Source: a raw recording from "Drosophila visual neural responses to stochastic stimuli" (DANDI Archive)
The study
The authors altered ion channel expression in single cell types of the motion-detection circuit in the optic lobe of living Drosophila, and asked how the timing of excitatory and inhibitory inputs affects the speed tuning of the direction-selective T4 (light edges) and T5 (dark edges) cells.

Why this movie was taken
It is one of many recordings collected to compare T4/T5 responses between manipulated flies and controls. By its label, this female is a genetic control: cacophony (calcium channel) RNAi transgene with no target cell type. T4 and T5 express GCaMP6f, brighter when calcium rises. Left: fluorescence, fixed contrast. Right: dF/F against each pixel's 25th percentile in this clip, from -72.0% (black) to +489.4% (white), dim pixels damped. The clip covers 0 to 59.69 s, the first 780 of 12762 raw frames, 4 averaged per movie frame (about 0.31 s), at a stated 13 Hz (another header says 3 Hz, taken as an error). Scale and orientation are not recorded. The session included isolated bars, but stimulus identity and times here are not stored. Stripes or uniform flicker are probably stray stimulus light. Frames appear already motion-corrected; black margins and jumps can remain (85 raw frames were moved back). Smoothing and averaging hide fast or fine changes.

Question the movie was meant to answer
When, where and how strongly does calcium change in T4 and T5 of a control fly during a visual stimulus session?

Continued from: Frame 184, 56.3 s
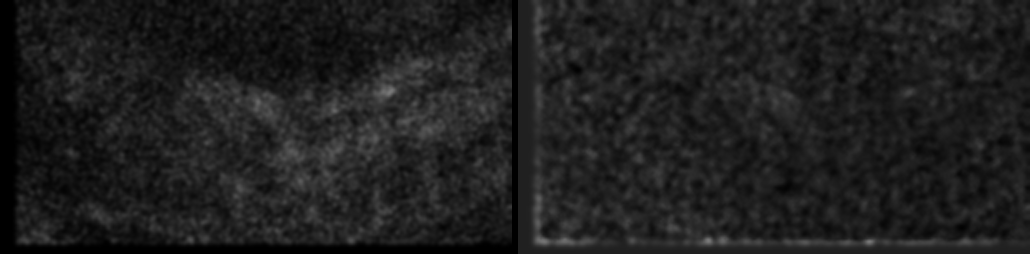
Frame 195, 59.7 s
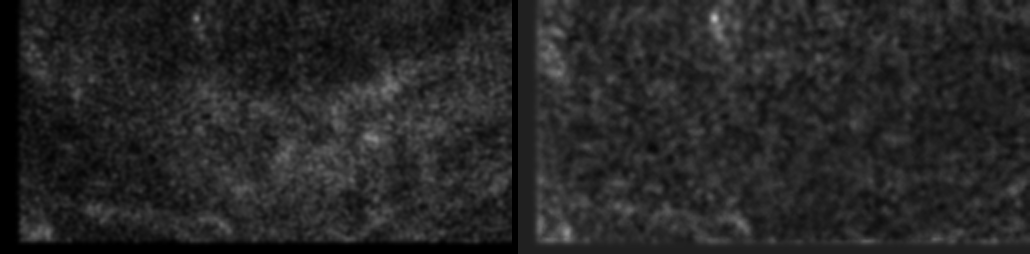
The T4/T5 population stays mostly near rest to the end of the clip, with weak, brief activity as a new stimulus probably begins. A small spot in the right part of the band brightens at 57.5-57.8 s. Calcium then rises modestly along the upper strand from 57.8 s and in a short process reaching from it toward the band, strongest at 58.2-58.5 s and largely gone by 59.1 s. Light scattered into unlabelled tissue climbs from about 57.5 s, and two other control flies give a broader response at this clip time. These columns were therefore probably driven by a change in the display, but too weakly here to recruit their neighbours. A small focus at the upper edge at 59.7 s could be the start of another response, but one frame cannot show that.

The lower-left strip sharpens to 57.8 s and is still visible at 59.7 s, without any active neighbours; as before, this looks more like tissue moving into focus than a calcium transient. The compact band focus stays at its resting level until it rises slightly at 59.4-59.7 s. The strand and band remain visible, so the quiet is probably mostly real, though weak responses could be missed.

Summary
T4 and T5 cells compare excitation and inhibition arriving from neighbouring columns with different delays, so each cell responds best to one direction of motion (known from other work). The columns form a retinotopic map, so an edge crossing the visual field should excite them in sequence.

In this fly, most labelled processes stayed near resting calcium while small groups fired briefly. Isolated foci came first (0.6-5.8 s). A wave then ran rightward from the upper-left processes through the whole band at 11.4-14.5 s, and again at 24.0-26.5 s. Leftward sweeps followed through the strand and the processes beyond it at 33.2-35.4 s and 45.2-47.7 s. The strand stayed near rest in the rightward waves, and the middle of the band nearly so in the leftward ones. Some processes behaved differently: streaks in the right part of the band stayed active from about 33.5 to 40 s, and one compact focus faded slowly after several responses. After a moderate response at 48.9-50.5 s the population was mostly quiet, apart from weak events from 57.5 s. Tissue movement and focus changes probably exaggerated some onsets and losses.

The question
The movie answers this partly. It shows when and roughly where calcium rises: along the band at 11.4-14.5 and 24.0-26.5 s, along the strand and beyond its left end at 33.2-35.4 and 45.2-47.7 s, and most extensively at 46.8 s. The strongest responses are several times baseline and reach the display's top at 12.6, 33.5 and 46.8 s; 0.0 s and about 56 s show rest.

Stimulus times are not stored, but two other control flies of the same label show waves in the same directions at these four times, so the waves are very probably stimulus-driven. Scattered light, high at about 9-26 and 33-50 s, probably follows display brightness. Strength is approximate, because the display saturates and focus and registration shifts alter both signal and baseline. T4 and T5 share one indicator and layers cannot be named. Speed tuning, and any comparison with manipulated flies, cannot be judged from this clip.

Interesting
1. Direction and place go together: rightward waves take the band, leftward waves the strand. They are probably lobula plate layers with opposite preferred directions, which sit side by side in other flies (PMC5582866). The right part of the band responds both ways, so the split is incomplete. I am fairly sure of the pattern, less of its cause. A layer marker and direction tuning measured for each process would decide.

2. Each direction recurs about 12 s later: rightward near 12.6 and 24.9 s, leftward near 33.8 and 46.2 s. The match across control flies favours a repeated stimulus over an intrinsic rhythm. Aligning the full recording to the stimulus log would confirm it, and show whether bar polarity differs between repeats.

3. Some processes stayed bright for seconds while neighbours faded: the compact focus at 0.9-4.9 s, 25.2-28.3 s and 46.5-50.5 s, and the band streaks to about 40 s. They may receive longer input or clear calcium more slowly. I am fairly sure of the difference, not its cause. Brief identical flashes, with a calcium-insensitive red marker to correct for focus, would separate these explanations.

